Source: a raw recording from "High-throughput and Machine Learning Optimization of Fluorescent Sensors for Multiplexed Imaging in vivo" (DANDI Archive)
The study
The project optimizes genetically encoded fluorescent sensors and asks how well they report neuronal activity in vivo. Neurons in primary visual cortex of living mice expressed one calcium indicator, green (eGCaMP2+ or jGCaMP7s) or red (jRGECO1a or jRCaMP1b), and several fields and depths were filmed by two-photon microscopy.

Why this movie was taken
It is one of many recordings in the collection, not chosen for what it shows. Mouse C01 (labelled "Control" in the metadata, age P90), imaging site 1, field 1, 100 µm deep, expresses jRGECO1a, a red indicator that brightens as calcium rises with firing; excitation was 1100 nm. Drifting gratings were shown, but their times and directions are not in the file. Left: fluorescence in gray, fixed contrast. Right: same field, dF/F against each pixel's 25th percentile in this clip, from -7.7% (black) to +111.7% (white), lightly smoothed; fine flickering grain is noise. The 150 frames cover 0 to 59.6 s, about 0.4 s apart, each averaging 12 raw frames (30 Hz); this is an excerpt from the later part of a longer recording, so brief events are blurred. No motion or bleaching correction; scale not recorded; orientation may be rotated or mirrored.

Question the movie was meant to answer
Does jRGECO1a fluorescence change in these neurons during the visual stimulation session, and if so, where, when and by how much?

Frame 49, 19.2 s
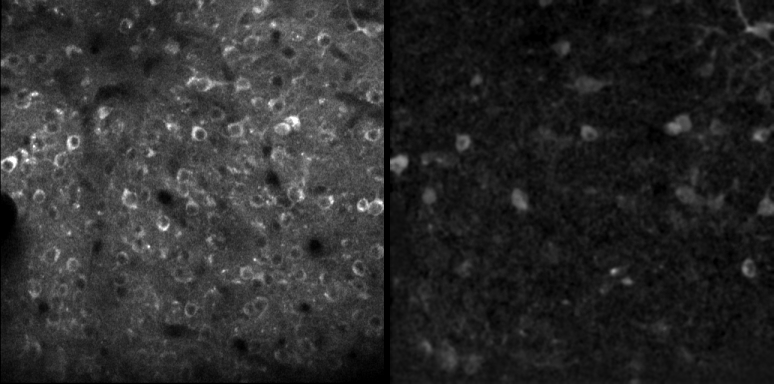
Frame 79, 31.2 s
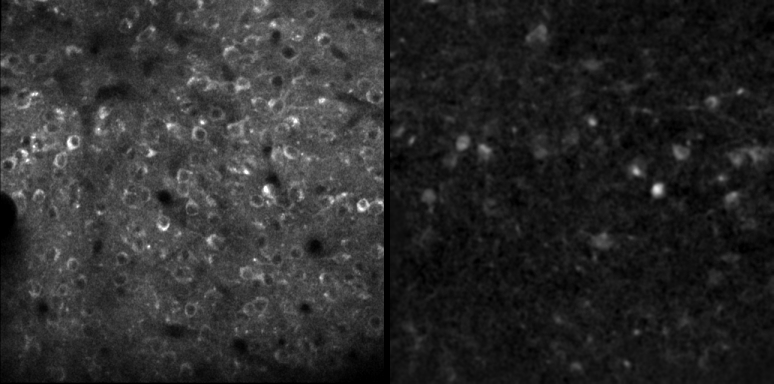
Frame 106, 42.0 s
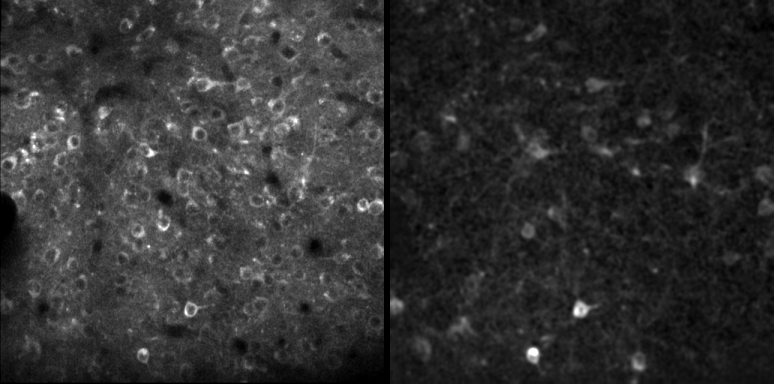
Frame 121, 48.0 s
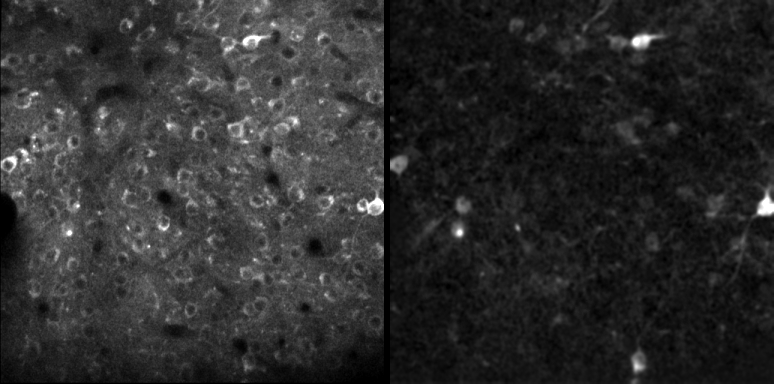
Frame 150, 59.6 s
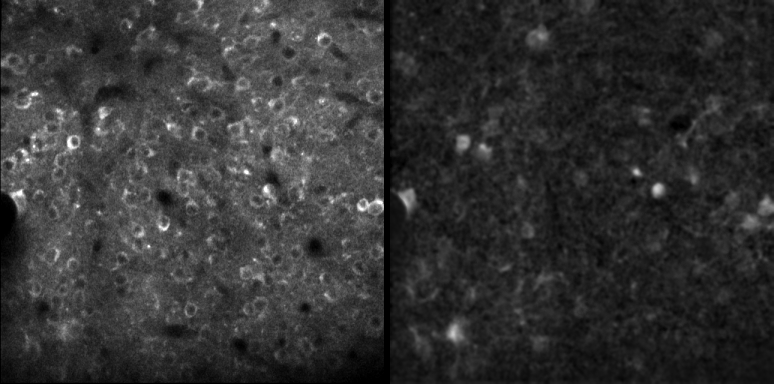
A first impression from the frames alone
Cells strongly active in the second 32 s cycle but not in the matching bouts of the first: possible direction selectivity. Seen: the kymograph cell steps up at about 35.6 s and again at about 43.6 s but shows no comparable rise at 3.6 or 11.6 s. The soma below the left vessel is strong at 50.8-54.4 s and not evident at 20.4-22 s. These exceptions sit inside an otherwise repeating sequence. Inference: if the second cycle shows the opposite directions of the same orientations, direction-selective cells should appear in one cycle only, and a broadly tuned one in two consecutive bouts. Trial-to-trial variability or changing state could do the same.

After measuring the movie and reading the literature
Two neurons active only in the second half-minute
In one minute of film of a mouse's visual cortex, where striped patterns probably appeared every 8 seconds, one neuron lit up at two pattern onsets but not at the matching ones 32 seconds earlier, and a second lit up once, before its pattern was due; the film is too short to tell direction preference from chance variation.

Neurons in mouse visual cortex often answer a drifting grating of one orientation, and some prefer one of its two directions of motion. The first reader suggested that two cells active only in the second cycle might show such a preference. The test that would decide this, seeing one direction twice, cannot be run: that needs 64 s, and every clip lasts 59.6 s.

Both cells (2 of 2) do what was described. The right-edge soma brightened by 61% and 73% in the bouts starting at 35.2 and 43.2 s, against at most 7% in four earlier ones. The soma below the vessel was flat until 50 s and then nearly doubled. Sideways drift was negligible. A focus check was ambiguous, but both rises are seen in resolved somata in raw crops. Averaging 12 raw frames blurs onsets by 0.4 s, too little to create the events or the vessel cell's 1.2 s lead; the percentile baseline was not used for the raw traces. The excerpt does matter: its length alone makes 'only in the second cycle' a comparison of single trials.

The stimulus rhythm is inferred. Two jRCaMP1b movies show a strong 8 s rhythm, and 123 of 369 onsets here fall in the 15% of time around grating onset. That fits a published protocol of eight directions, five repeats, 320 s (PMC4846379). Among 216 other cells, patterns 32 s apart were more alike (mean r 0.56, 3 pairs) than the 18 other pairs (0.10; P=0.0095). Either one orientation returned reversed or one stimulus returned unchanged; which is untested.

The two cells part company. The edge cell's only two onsets lie at grating onset, so it is probably visually driven. The vessel cell began about 1.2 s before its inferred grating, so that grating cannot explain its first rise.

Is the edge cell direction-preferring? Untested. Four of 218 cells showed its pattern, against 4.64 by shuffling (P=0.70), and four other thresholds gave no excess either. This does not rule out tuning in one cell, but gives no population support. Strong responses often weaken at the partner bout: the median ratio was 0.62 in 36 responses, and 17% nearly vanished. Published work warns that one noisy trial can give a direction index near 1 (PMC8114876).

Further points against: the same mouse's second field gave 2 of 205 such cells (P=0.22) and no grating locking above background, and no 8 s whole-field rhythm. I put direction preference at 35%. The full 321 s recording with directions would settle it. The observation is real and ordinary.

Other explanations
1. Same stimulus every 32 s (four conditions, not eight): the edge cell's silence would then be pure variability or state. Not excluded, since matched patterns look the same either way. Against: 9640 frames at 30 Hz is 321 s, and the published protocol is 8 directions x 5 trials in 320 s. About 15%, counted inside the 60% above (inference).
2. Trial-to-trial variability: among 36 strong locked responses (>0.3 dF/F) the median partner ratio was 0.62, and 17% had a partner below 10%. Such failures are common, though these may themselves include direction preference. Displaced windows gave 24-41 one-sided pairs against 57 in the true window, so many but not all one-sided pairs can be background.
3. Change of state: onsets per 12 s were 75, 45, 82, 99, 68; one-sided pairs were 22 first-only and 35 second-only. Compatible with a modest rise, not a global switch. The edge cell's slow creep from 32 s fits it weakly.
4. Motion or focus: lateral drift excluded; the focus test is ambiguous. A fast rise and decay over seconds in one resolved soma speaks against it (inference). <5%.
5. Bleed-through: ring soma resolved, rise survives subtraction, nearest other ROI 21 px away. Neuropil rises with it by up to about 0.17 but much less than the cell. The cell at (242,345) fires at 11.2 s too, when the edge cell is silent. <3%.

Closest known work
Nearest: PMC4846379 (opened, passages). jRGECO1a in mouse V1, 4 s blank then 4 s grating, eight directions 45 degrees apart, five trials, 320 s; responses reported stable across trials and tuned to orientation. Same indicator, area and inferred timing; differs in known directions and averaged repeats. What is left as new: nothing beyond two example cells.
PMC6181368 (opened, passages): jRGECO1a transgenic mice, eight directions, single trials and five-trial averages in V1; transgenic expression and anesthesia.
PMC7092962 (opened, passages): direction modulation averaging 0.22 in the strongest responders of superficial layer 2/3, lower than deeper; uses repeated trials, which we lack.
PMC8114876 (opened, passages): a direction index near 1 can come from one small single-trial event. This is the main caution.

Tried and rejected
Drift and repeated frames: not the cause. Excess of edge-like cells: not found at any of five settings. 64 s autocorrelation: impossible in 59.6 s. Whole-field rhythm in the main movie: autocorrelation at 24 s (0.40) exceeds 32 s (0.27), so the 32 s claim rests on cell patterns only; rec_16245590 showed no 8 s rhythm in the whole-field mean (-0.03 at 8 s). Its 32 s cell correlations were 0.45, 0.08, 0.23, only partly above other lags (up to 0.24). Tile maps in jRCaMP1b movies: 32 s pairs (0.04-0.19) no more alike than others; the same method found 32 s matching in the main movie (0.53-0.62). A gray-window control for pattern similarity failed to compute. A focus test was ambiguous. Statistics treat ROIs as independent, although synchronous bursts mean they are not; thresholds were chosen by hand.

